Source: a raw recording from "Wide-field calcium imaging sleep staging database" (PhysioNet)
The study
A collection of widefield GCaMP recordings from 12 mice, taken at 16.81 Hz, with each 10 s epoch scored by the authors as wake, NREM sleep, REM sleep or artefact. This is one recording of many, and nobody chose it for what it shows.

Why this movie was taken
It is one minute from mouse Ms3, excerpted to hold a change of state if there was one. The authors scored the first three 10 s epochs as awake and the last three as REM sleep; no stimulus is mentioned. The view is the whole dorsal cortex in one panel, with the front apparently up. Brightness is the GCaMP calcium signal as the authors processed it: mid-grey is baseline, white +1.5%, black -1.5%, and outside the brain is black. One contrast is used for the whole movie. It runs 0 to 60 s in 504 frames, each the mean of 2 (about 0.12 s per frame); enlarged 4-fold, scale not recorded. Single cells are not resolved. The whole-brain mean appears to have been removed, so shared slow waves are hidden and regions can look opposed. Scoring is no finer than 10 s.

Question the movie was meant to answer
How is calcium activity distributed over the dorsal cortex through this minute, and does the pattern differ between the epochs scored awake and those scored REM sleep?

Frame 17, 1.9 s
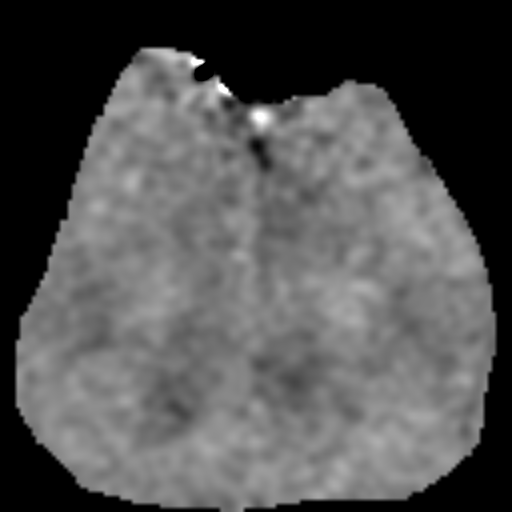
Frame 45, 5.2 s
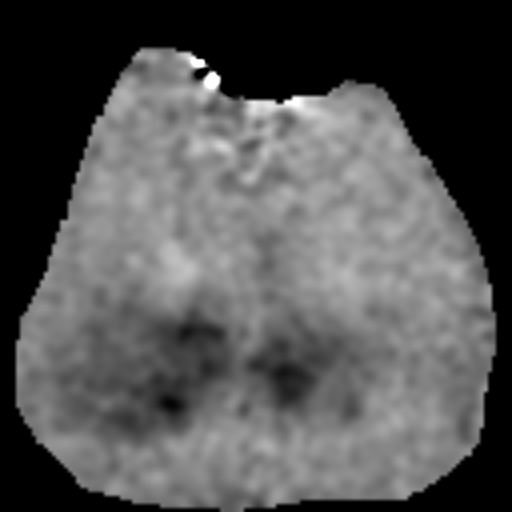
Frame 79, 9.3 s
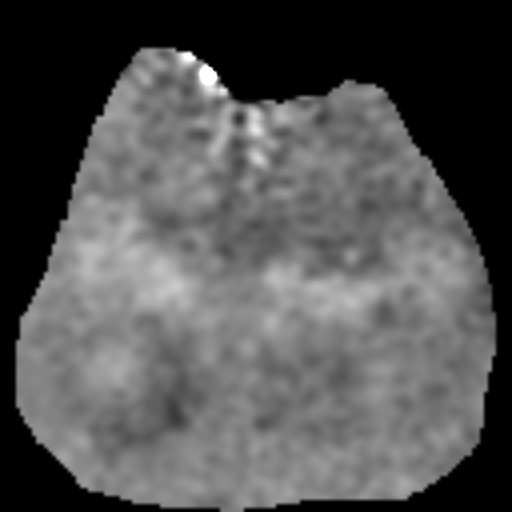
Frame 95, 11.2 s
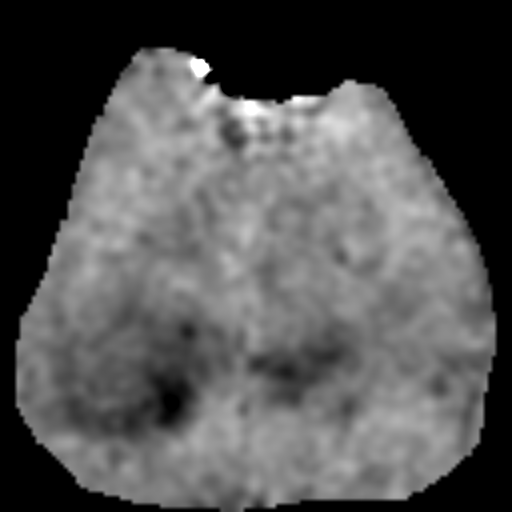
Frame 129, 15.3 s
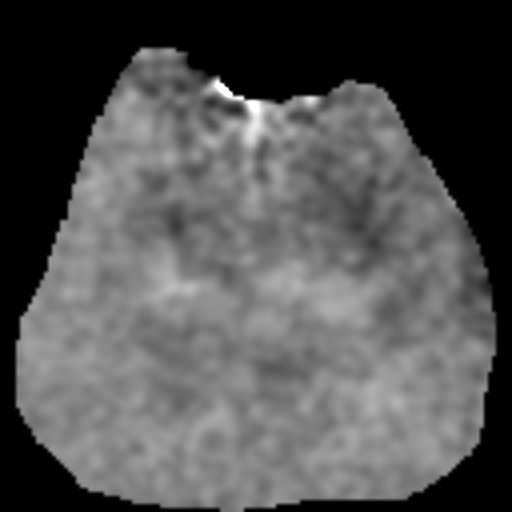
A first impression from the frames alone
The low zone moves forward and laterally over the minute. Seen: the deficit covers visual and medial posterior cortex at 1.7 and 13.6 s, narrows to a parietal-retrosplenial strip by 25.6 s, reaches somatosensory cortex at 35.9 s, is mainly lateral somatosensory at 44-48 s, and is somatosensory with lateral frontal-motor at 54-56 s. It falls back at 37.6, 41.0 and 51.5 s. The movement starts in wake-scored time and crosses the scored boundary without a step. Inference: a slow reordering of regional drive over tens of seconds, such as graded neuromodulatory change, may lie under the fast switching. Two unrelated processes, posterior release and later somatosensory quietening, could look the same, and mean removal could add to it.

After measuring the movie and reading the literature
Quiet cortex zone jumps forward near REM
In one minute from wake-scored to REM-scored time, the relatively dim part of a mouse's cortex ends further forward and, on the left, further out, but its forward moves are five brief jumps and an equally large net forward shift occurs in a mostly wake recording.

Three limits come first. This is the only wake-to-REM movie in the list; no raw signal, EEG or reflectance is available; and the order-of-minima test I first used cannot tell travel from switching, because fixed patterns switched at the real times score 0.65 against 0.49 in the movie.

The net shift is real in this minute. Ten-second medians of the low zone's front-back position go from 0.32 to 0.55 (rho 0.44, p = 0.008). The lateral trend is larger by rank (0.73) but p = 0.097.

The zone does not creep forward. It makes five forward bouts and returns after four of them within the minute; the last is still high until about 59 s. Two bouts fall in wake-scored time and reach as far forward as the last, though about half as deep. Inside rear frames and inside forward frames there is little front-back drift (0.25, 0.09). Against my reading, smoothing the switching away leaves a forward (0.82) and outward (0.80) trend. But slow front-back position is flat until 30 s, so it does not begin in wake-scored time, and the outward drift at the rear is on the left only (0.59 against -0.17). Left lateral somatosensory cortex reaches -1.02% while the right is at +0.05%.

The best reading is that posterior-low and anterior-low patterns alternate while visual and retrosplenial cortex become relatively brighter, with a separate left lateral episode. Local spread is not excluded: parietal cortex is lowest near 32 s and left somatosensory near 45 s. Gradual and step accounts of the posterior release fit equally. Neuromodulation is untested.

Forward shift accompanies 3 of 3 opened REM entries in two mice, this one included. It is not special to REM: mostly-wake Ms3_fc1 shifts as strongly (rho 0.46, p = 0.019), and forward bouts are commoner in the wake movies (16 and 11 against 5). Wake-only Ms1 lacks the forward trend but has a lateral one as large. Ms9 looks more gradual than the main movie. 

Processing could contribute. Mean removal turns a posterior rise into an anterior fall, the excerpt cuts off many minima at its ends, and a vascular wave at REM entry runs forward from retrosplenial cortex over about 15 s. Posterior brightening and quick jumps argue against blood as the whole cause.

The nearest paper opened, PMC9653484, already reports raised retrosplenial/visual and suppressed motor activity in REM, transient switching, and a rise before REM from NREM. What remains new is one scored wake-to-REM example with a left-sided middle stage. The record has no paper. The slowly moving zone should be dropped as a finding.

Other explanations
1. Ordinary wander of cortical patterns in wake or drowsiness, unrelated to REM. FOR: Ms3_fc1 AP rho 0.46 and Ms1_fc2 lateral rho 0.55; bouts commoner in wake. AGAINST: deep posterior brightening at 53-60 s. About 20%; about 45% for the left lateral stage. 
2. Slow vascular residue. FOR: blood volume rises at REM entry from retrosplenial cortex, anterior ~15 s later (PMC13408869); fine spatial structure rises 0.055 to 0.093% here, though it already reaches 0.080% in wake at 20-25 s. AGAINST: posterior cortex brightens; fast jumps. About 12% as main cause. 
3. One graded, possibly neuromodulatory, sweep. FOR: slow component trends; lateral drift within classes; Ms9 ramps. AGAINST: no AP drift within classes, left-only middle stage, flat slow AP before 30 s. About 8%. 
Contributors, not exclusive: mean removal makes occipital rise look like sensorimotor fall (rank zone is immune to plain subtraction, not to per-pixel regression); the 60 s excerpt censors minima (only 2383 of 5593 deep pixels have minima away from its ends); 2-frame averaging is too brief to create the trend; scoring is coarse and direct wake-to-REM is unusual.

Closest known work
PMC9653484 (opened, text only) is nearest: widefield calcium in mice with global signal regressed. SAME: motor cortex suppressed and retrosplenial/visual raised in REM; transient switching between REM-like and opposing patterns; linear rise of REM-like pattern over 20 s before NREM-to-REM (caption of Fig. 6a says so). DIFFERENT: not scored wake-to-REM; no tracking of the low zone; no left lateral stage. Left as new: one scored wake-to-REM example and its left-sided middle stage. 
PMC13408869 (opened): blood volume rise from RSC forward over ~15 s at REM; vascular, not calcium. 
PMC7758068 (opened, passages): large blood volume rise in NREM and REM. 
PMC12459234 (abstract only): gradients at awakening in human EEG.

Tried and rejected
Time-of-minimum order as a test of travel: withdrawn, fixed patterns also score high. Two fixed maps only: fails. Frame duplication, saturation: not the cause. Threshold choice: direction unchanged. fc7 REM map as template: weak match even at the end (0.29), and 30-50 s is closer to fc7 wake.

